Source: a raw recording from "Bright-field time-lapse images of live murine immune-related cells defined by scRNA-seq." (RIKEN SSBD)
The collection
Single live mouse cells were filmed in bright field, then isolated by an automated cell picker and profiled by single-cell RNA sequencing, which gave each cell its type. One set covers three cell lines; the other, to which this file belongs, covers primary peripheral blood mononuclear cells (CD4+ T, CD8+ T and B cells).

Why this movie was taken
It is one recording of many, made to pair a cell's live images with its sequencing-defined type; it was not chosen for a particular event. It shows one primary CD8+ T cell. No treatment, stimulus or control is recorded; medium, temperature and substrate are unknown. Greyscale transmitted light, Nikon Ti2-E inverted microscope, 20x objective, one focal plane; there is no reporter, and brightness is optical contrast that depends on focus. 30 frames, 1 min apart, 0 to 29 min. The field is a 32 x 32 µm crop, apparently re-centred on the cell in each frame, so travel across the dish cannot be read. Frames were enlarged 4x from 100 x 100 px (0.08 µm per pixel as shown), with one fixed contrast; none were dropped or averaged.

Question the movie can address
What do this cell's outline, size and internal contrast look like over 29 min, and do they change?

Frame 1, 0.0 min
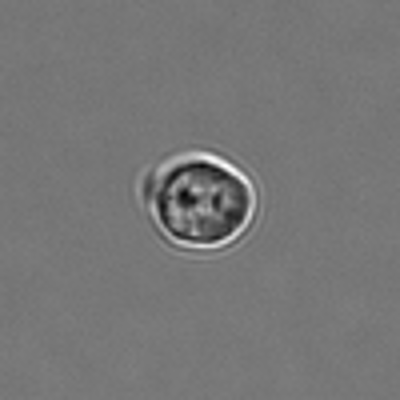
This CD8+ T cell is a circulating lymphocyte that uses its receptor to survey other cells for peptides on MHC class I and, once activated, can become a killer. In resting T cells generally, a large nucleus of condensed chromatin nearly fills the cell, leaving a thin rim of cytoplasm with few mitochondria. Beneath the membrane, cortical actin and myosin, tied to the membrane by ezrin-family proteins, keep the cell round; local loosening or actin assembly lets it bleb, ruffle or polarise. The recording asks how far outline, size and internal texture vary over half an hour with no recorded stimulus, so appearance can be matched to sequencing-defined type.

The cell now looks intact and compact, about 7 µm across, as expected for a small, unactivated lymphocyte, although size alone cannot prove quiescence. Its outline is mostly smooth, flattened along one shoulder, and a shallow, faint lobe extends about 1 µm beyond the main body on one flank. This is probably a small bleb or ruffle, though membrane lying out of focus could look similar. Two dark patches inside are probably dense chromatin or nucleoli, but organelles or nuclear folds could give the same contrast. One frame cannot show whether the lobe is growing, retracting or stable.

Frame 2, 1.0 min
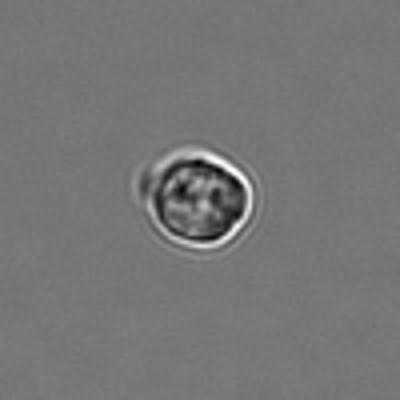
The T cell keeps its compact size while its cortex reshapes slightly. The flank opposite the lobe, rounded a minute ago, has straightened, so with the already flattened shoulder it now gives that end of the cell a blunter, more angular profile. Small local shifts in actomyosin tension could do this within a minute, but a slight roll of a loosely attached cell would present a different outline too.

The lobe persists at the same place, with nearly the same reach beyond the body. In other cells, blebs typically swell within seconds and are pulled back over a minute or two as actin and myosin reassemble beneath them. Its survival therefore fits a slowly retracting bleb or a steadier membrane fold, and one interval cannot separate these.

Inside, both dark patches keep their rough positions, but the larger has become less compact. Slight rotation or a focus change is likelier than real chromatin reorganisation in one minute.

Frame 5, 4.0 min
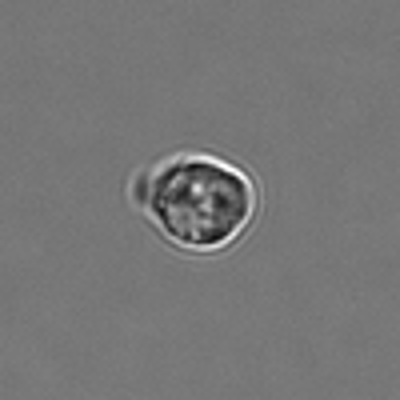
The T cell is slowly pushing its flank lobe outward. The lobe has gained roughly half a micrometre since 1 min, mostly by 3 min, and the body wall beside it has straightened into a taper leading toward its base. Together these changes suggest mild polarisation of the cell rather than membrane swelling alone. The lobe has now lasted four minutes and lengthened, so the slowly retracting bleb I considered earlier no longer fits. Actin assembly in a ruffle or small pseudopod, or a persistent membrane fold or uropod-like tail, is likelier; a slow roll exposing more of the lobe remains possible. Without visible travel, it cannot be called front or rear.

Inside, a compact refractile spot has emerged beside the larger dark patch, strongest at 3 min and still present. It is probably a vesicle, lipid droplet or other organelle moving or rotating into focus, since new formation this fast is less likely. The cell body keeps its size and unbroken edge, so nothing suggests swelling or lysis.

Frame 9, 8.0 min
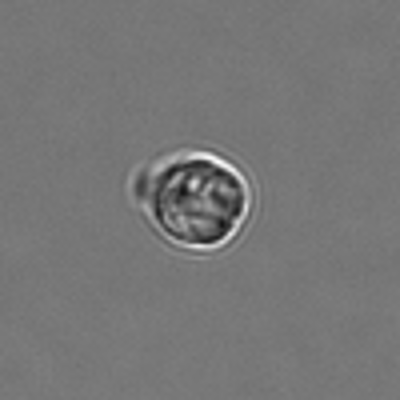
The T cell has stopped extending its lobe and is holding it, while the main body rounds up slightly. The lobe keeps essentially the same reach and site from 4 to 8 min, and the straight taper beside its base has softened into a curve. My earlier reading of developing polarisation therefore gains no support. A stable fold or small uropod-like protrusion now fits better than an actively advancing pseudopod, although balanced actin assembly and retraction could also hold it in place. Modest, more even cortical tension would round the body, as would a small roll of the cell.

Inside, the refractile spot persists beside the larger dark patch, favouring a lasting organelle, such as a vesicle or lipid droplet, over a passing focus effect. The opposite half shifts gradually from granular texture to a smoother zone bounded by a curved dark line. This could be a nuclear fold or the nuclear edge turning into view, but a focus change could produce it too.

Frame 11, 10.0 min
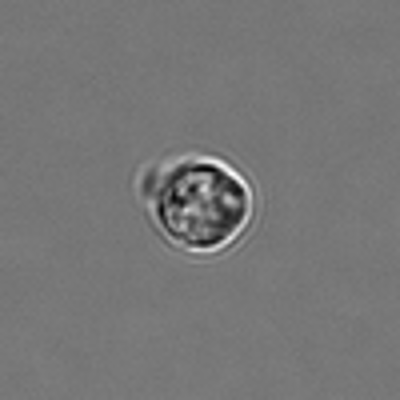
The T cell is still remodelling its surface, and the rounding noted at 8 min has not lasted. By 9 min the flank opposite the lobe draws into a blunt corner between two straighter edges, and by 10 min the corner has softened although the edges remain. Uneven cortical tension that rises and relaxes could do this within minutes, probably without committed polarisation; a small roll is the main alternative. The lobe persists, sitting slightly farther around the outline and perhaps reaching a little less, too small a change to call retraction.

Inside, the curved line and smooth zone have broken into coarse granules by 10 min, so a lasting nuclear fold now looks less likely than a structure passing through focus. The original refractile spot fades at 9 min, and a bright patch lies near its place at 10 min, weakening my case for one stable organelle. Another bright spot strengthens near the opposite flank; rotation or focus could explain both more readily than new organelles. The body keeps its size.

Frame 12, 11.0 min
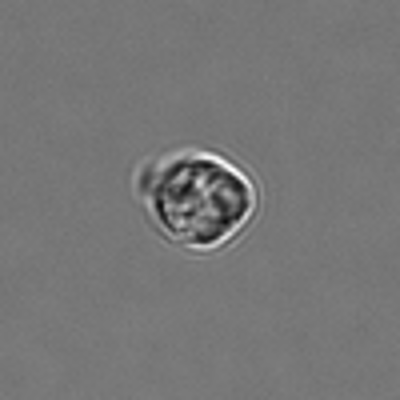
The T cell is drawing the flank opposite its lobe back into a corner, so the softening at 10 min was brief. The two edges meeting there are straighter, and the body is perhaps half a micrometre longer along the lobe-to-corner axis, with little change across it. A corner that returns at about the same site suggests a local, repeated difference in cortical tension or actin assembly, probably weak and reversible. A small rocking of the cell could also turn the same angular profile in and out of view. The lobe keeps its reach and site, so it is not driving the elongation.

Inside, the bright spot near the corner has spread into a dimmer patch bordered by a dark curved band, while the dark patches beside the lobe now look joined. These changes within a minute probably reflect contents shifting through focus, and argue against reading the spot as a discrete organelle. A bright spot still lies beside the dark patch, but its identity remains uncertain.

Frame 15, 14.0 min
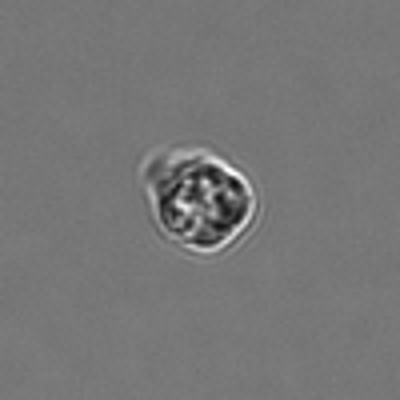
The T cell is merging its lobe into a broader cap along the neighbouring shoulder. The lobe looks less like a separate knob at 12 and 13 min. By 14 min its base has widened into a pale margin, and the dense, granular contents lie farther from that edge, with the clearest change in the last minute. The margin is probably organelle-poor cytoplasm or folded membrane, with the nucleus sitting off-centre. The lobe has also slid 15 to 20 degrees farther around the outline in three minutes, speeding up the drift noted at 10 min. This fits a roll as well as remodelling of its actin-supported base, so I trust a fixed attachment site less than before.

The opposite corner has rounded again, consistent with weak, reversible shape changes rather than committed polarisation. A dark spot sharpens near that flank at 12 to 13 min, then merges into a broader patch, probably because contents move through focus. The body shows no sign of swelling.

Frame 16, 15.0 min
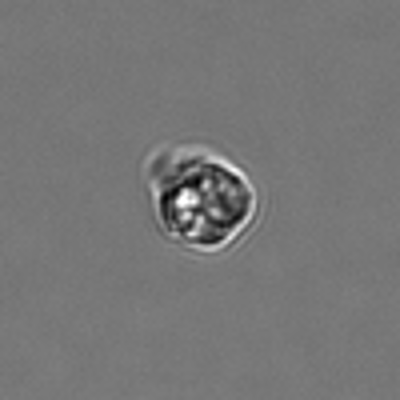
The T cell keeps its broad cap and now shows a sharper boundary between that cap and its denser interior. A pale line edged by dark bands curves across the base of the cap, while the cap's outer margin has moved outward only slightly, if at all. The boundary is probably the nuclear edge, with organelle-poor cytoplasm or folded membrane beyond it, which supports the off-centre nucleus suggested at 14 min. A membrane fold lying over the body could draw the same line.

Just inside this boundary, the elongated bright patch has become a rounder, much brighter spot about 1.5 µm across, while the granules in the opposite half have softened. Because the two halves change differently, a tilt or roll through the focal plane, or local movement of contents, fits better than a uniform focus shift. The spot may be a vesicle, a lipid droplet or a lens-like part of the nucleus, although its width makes a single small organelle less likely; one minute cannot show that it newly formed. The flank opposite the cap keeps its straight edge, and the body shows no sign of swelling.

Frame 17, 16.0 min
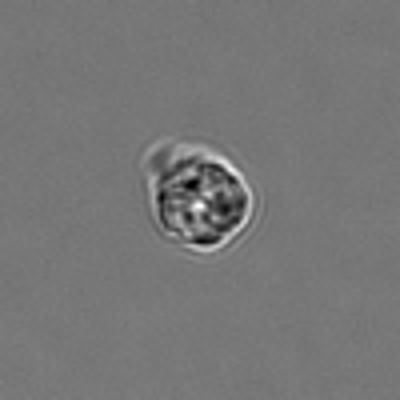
The T cell keeps its outer form while the pattern inside it changes throughout within a minute, the most complete internal change so far. The bright spot beside the cap has given way to grey streaks, and a smaller one shines about 1.5 µm away, near the cell centre, where the contents were darker. Some neighbouring bright granules have also turned dark. One vesicle or droplet could travel that far in a minute, but so many changes at once fit contents tilting or shifting through focus better, because a transparent structure can switch between bright and dark. I therefore give less weight to the 15 min spot as a discrete organelle.

The cap and its lobe persist with almost the same reach, although the lobe slides a few degrees farther around the outline, and the straight flank opposite remains. A dark band still marks the base of the cap, but its pale line has become diffuse, so calling it the nuclear edge is less secure. With no swelling or loss of the edge, the internal changes give no evidence of activation or damage.

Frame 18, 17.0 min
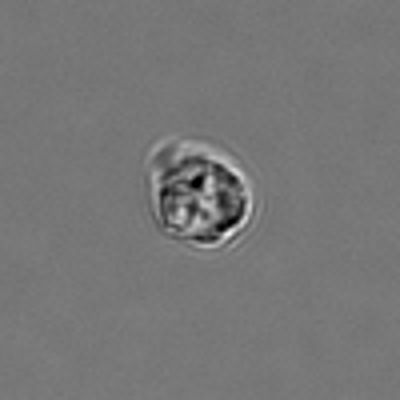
The T cell extends the pale cap margin farther along the shoulder next to its lobe, while its dense contents sit slightly farther from that edge. The dark band at the cap's base now forms a more continuous arch, modestly restoring support for an off-centre nucleus beneath organelle-poor cytoplasm or folded membrane. The lobe keeps its reach, so the cap is not spreading at its expense. A small roll could also expose more of this margin.

On the flank opposite the lobe, the edge straightens and perhaps dips slightly, with a thick dark band just inside it. Local cortical tightening could do this, but tilt could too.

Inside, the central bright spot has dispersed into grey streaks within a minute, further evidence against one stable vesicle or droplet. The dark patch beneath the cap, by contrast, persists and sharpens, so it is probably a real dense structure, perhaps chromatin. The cell keeps its overall size.

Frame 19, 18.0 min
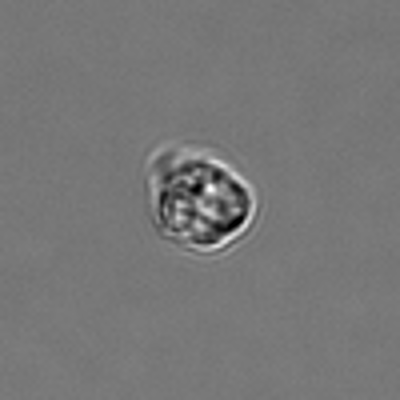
The T cell draws its shoulder straight and loses the far part of the pale cap, reversing the spread seen at 17 min. The cap margin now stays mostly beside the lobe, and farther along the shoulder a sharp edge lies close against the dense contents. That edge meets the flank opposite the lobe at a blunt corner, which reaches only about 0.2 µm farther out. The slight dip in that flank has smoothed away. Local cortical tightening along the shoulder could do this, pushing contents toward the corner, but a small roll would hide the cap margin just as well. Either way, the cap's spread was not lasting growth.

A compact bright spot reappears beside the dark patch, whereas the patch itself and the thick band inside the opposite flank persist. The spot may be a returning organelle, but its repeated fading still favours contents crossing focus. The lobe keeps its reach, and the body shows no swelling.

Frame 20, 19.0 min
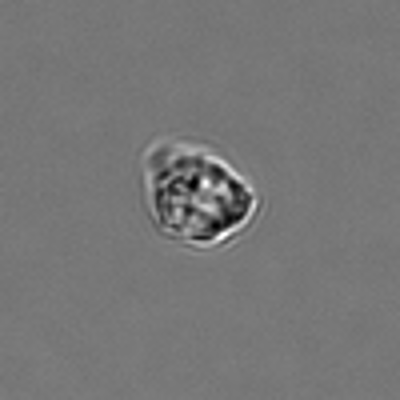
The T cell sharpens the corner opposite its lobe into a tapered tip, so the blunt profile at 18 min was a step toward stronger angularity. The shoulder and the flank beyond the corner now run almost straight into it. The tip reaches roughly a third of a micrometre farther from the internal dark patch, with little change in the cell's width across that axis. Actomyosin tightening along both edges, or a little actin assembly at the tip, could draw the cell out this way. A roll could present the same profile, and earlier corners relaxed within minutes, so lasting polarisation is not established.

Dense contents extend into the tip, while the thick band inside the adjoining flank breaks into patches. The dark patch and bright spot keep their spacing, modestly favouring real neighbouring structures over a fleeting focus effect, though the spot's identity stays unknown. The lobe persists, perhaps slightly farther out, and the pale cap remains beside it.

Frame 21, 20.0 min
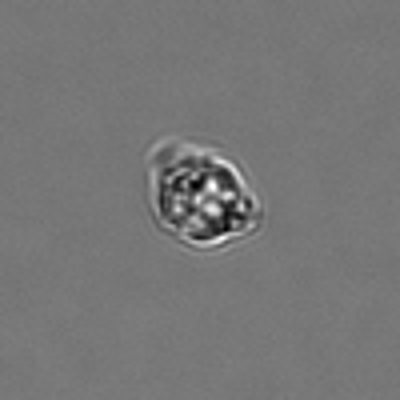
The T cell turns its tapered tip into a distinct protrusion opposite the lobe, the clearest change in outline so far. The edges that ran straight into the tip now dip inward on both sides, marking off a projection roughly 3 µm wide from a rounder main body. The projection is not simply the old tip standing out: its far end lies roughly 25 degrees farther from the shoulder, and the cell's longest dimension grows by about 0.4 µm. So the cell both narrows at the projection's base and pushes new outline outward. Local actomyosin contraction there, with cytoplasm pushed or actin assembled beyond it, could produce this. Granular contents fill the projection, which fits a small pseudopod or cytoplasmic bulge better than a newly formed bleb, which is typically organelle-poor in other cells.

The lobe and dark patch barely move, making a whole-cell roll a weaker explanation than for earlier corners. The cell now has projections at opposite ends, but without visible travel neither is a proven front or rear. Several interior spots brighten together, probably as the rounding body alters focus.

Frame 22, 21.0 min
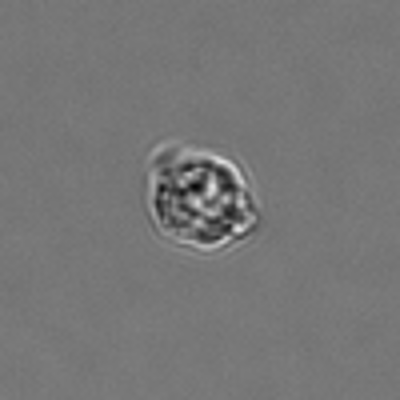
The T cell is drawing its new protrusion back toward the body, so the clear bulge at 20 min has lost definition within a minute. The rounded end has become a shorter, angular wedge. Its flank farther from the shoulder has pulled in by roughly half a micrometre, the point itself by less, and the dips at its base are shallower. Disassembly of supporting actin, or contraction beneath that flank, probably accounts for this. It fits a tentative, reversible protrusion better than a committed leading edge. The lobe and dark patch stay in place, so a whole-cell roll remains a weaker explanation, although the protrusion alone could have tilted out of focus.

A bright spot now sits at the wedge's retracting edge; it may be folded membrane or a small organelle. The several bright interior spots of 20 min dim or change shape together, which supports an optical change rather than a rearrangement of organelles. The main body keeps its size and an intact outline.

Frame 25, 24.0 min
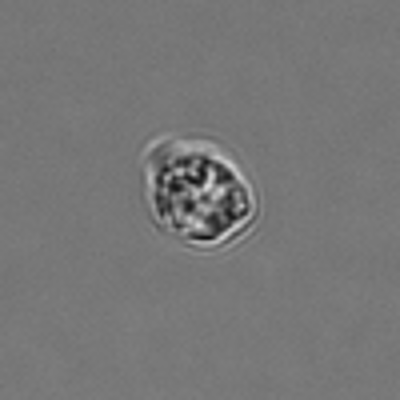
The T cell takes back most of its protrusion by 22 min, supporting the reversible probe I proposed at 21 min. A rounded end remains, with fine granules between the edge and a curved dark band. These granules are probably organelles in cytoplasm drawn back from the protrusion, beside the nuclear edge. By 24 min two straighter edges meet there in a blunt corner without a narrowed base, and the cell is about a third of a micrometre longer again along the lobe-to-corner axis. The cortex is therefore probably still under uneven tension, without a renewed protrusion.

Meanwhile the pale cap beside the lobe broadens again, most clearly at 23 to 24 min, with dense contents set slightly farther from its margin. Cytoplasm displaced by the retraction could help fill it, but a slight tilt could expose it too. The lobe's outline persists while its dark centre pales almost to the surrounding grey; it may be flattening, or lying at a different height from the focal plane. The dark patch persists, though its shape changes. The body shows no swelling or rupture.

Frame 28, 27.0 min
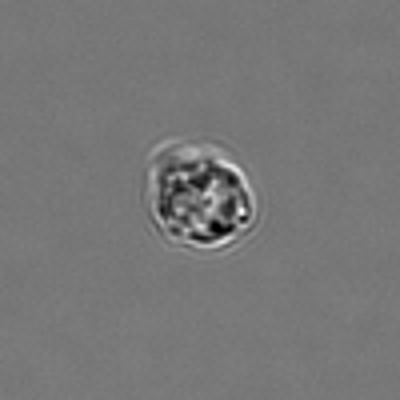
The T cell lets the cortical tension around its old probing site relax, and the blunt corner left after the protrusion was retracted rounds off. The straight edge on one side of that corner begins to curve by 26 min and is convex by 27 min, while the shoulder also bows outward. More even actomyosin tension would round this end, as could a slight roll, and only a small bump remains at the old corner. The lobe and broad pale cap persist. About a quarter-turn from the lobe, however, a small dark patch appears just under the edge at 27 min and a shallow notch sets off a slight bulge around it, so tension is evening out at one site while the cortex begins to yield at another.

Inside the former corner, a bright spot paired with a dark one is present at 25 min and strongest at 27 min, holding nearly the same place, probably a vesicle or lipid droplet held near the cortex. A nearby dark patch deepens at 25 min and joins the dark band under the flank by 27 min. Dense contents may be settling against the rounding cortex, but a focus shift could deepen it too. The cell neither swells nor loses its intact edge.

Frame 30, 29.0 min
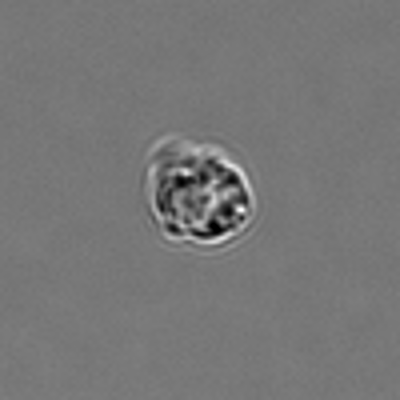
The T cell ends the recording still remodelling its cortex: the bulge that began at 27 min is better defined, while the former corner stays rounded. The bulge lies about a quarter-turn from both the lobe and that corner, its contents darken each minute, and by 29 min a clear rim outlines it beside the notch. Dense contents make a cytoplasmic bulge beside locally tightened actomyosin likelier than a fresh, clear bleb, though a tilt could exaggerate it. The lobe also separates from the pale cap by a shallow dip, without reaching measurably farther out.

The bright spot near the former corner persists while its dark partner fades somewhat at 29 min, modestly strengthening the case for a real vesicle or droplet. Beneath the cap, the darkest contrast now lies nearly 2 µm closer to the lobe's base than the patch that dominated at 25 min. A second dense patch has sharpened there as the first weakened, probably partly through focus, so neither is a dependable landmark.

Over 29 min, the cell shows no lasting size change and keeps an intact edge while making small, mostly reversible shape changes around a lasting lobe. This fits a living, weakly polarised lymphocyte, but cannot establish its activation state or CD8 identity.

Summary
A circulating CD8+ T cell keeps its compact form by balancing cortical actomyosin tension against the pressure and bulk of its contents, mainly the nucleus; local imbalance lets it ruffle, bulge or probe. This cell stays about 7 µm across with an intact edge for 29 min. A side lobe, present at 0 min, lengthens by about half a micrometre by 4 min and never disappears, though its dark centre fades late. From 12 to 17 min it slides around the outline and joins a paler cap, probably organelle-poor cytoplasm or folded membrane, which later shrinks and broadens again. The opposite end forms and loses shallow corners at 9–14 min, then sharpens from 18 min into a granular protrusion at 20 min. The cell begins withdrawing it at 21 min and has lost most of it by 22 min, leaving a blunt corner that rounds off by 27 min. A small bulge starts elsewhere at 27 min and is well defined by 29 min. Local contraction and actin turnover probably drive these changes, though rolling could mimic some. Neither end is a proven front, and activation cannot be judged.

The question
The movie answers this partly. Outline clearly changes: a smooth body with one faint lobe (0 min) becomes two-ended (20 min), then compact but notched (29 min). These changes are modest: two other CD8+ T cells in the collection stretch to about twice as long as wide, whereas this one never exceeds about 1.3 times. Overall size shows no clear lasting change, but one focal plane cannot give volume. Internal contrast also changes, from two fairly discrete dark patches (0 min) to coarser granules (10 and 16 min), several bright spots (20 min) and extensive dark patches (29 min). The bright edge dims by roughly a third between the opening minutes and 20 min, so the cell may have flattened, or its height relative to the focal plane may have changed. The cause is unresolved, because rolling or focus drift can alter texture without altering the cell. One cell, sequenced after imaging, cannot show whether any feature distinguishes CD8+ T cells from CD4+ T or B cells.

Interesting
1. The lobe shifts roughly 35 degrees around the outline, mostly between 8 and 17 min. The internal pattern appears to turn the same way over that period, but less, by perhaps 20 degrees, and the flattened shoulder does not follow. Rolling alone therefore explains this poorly; the lobe may also slide along the cortex. Because the interior changes greatly at 14 to 16 min, the dark patch seen afterwards may not be the earlier one. Confidence is moderate for the lobe's shift, low for the internal turn and the cause. Nuclear and membrane dyes with fast z-stacks would separate rolling from cortical flow.

2. The opposite protrusion forms and is mostly retracted within about four minutes (18–22 min), while the lobe persists. The two ends may differ in cortical support, the lobe perhaps being uropod-like. Confidence is high for the contrast in persistence, low for the mechanism. Imaging LifeAct, myosin and phospho-ezrin, with mild Arp2/3 or myosin inhibition, would test it.

3. A bright spot persists at the former protrusion site from 25 to 29 min. It could be a vesicle or lipid droplet left near the cortex after retraction. Confidence is low. Lipid and lysosome dyes, with tracking across repeated retractions, would test identity and association.

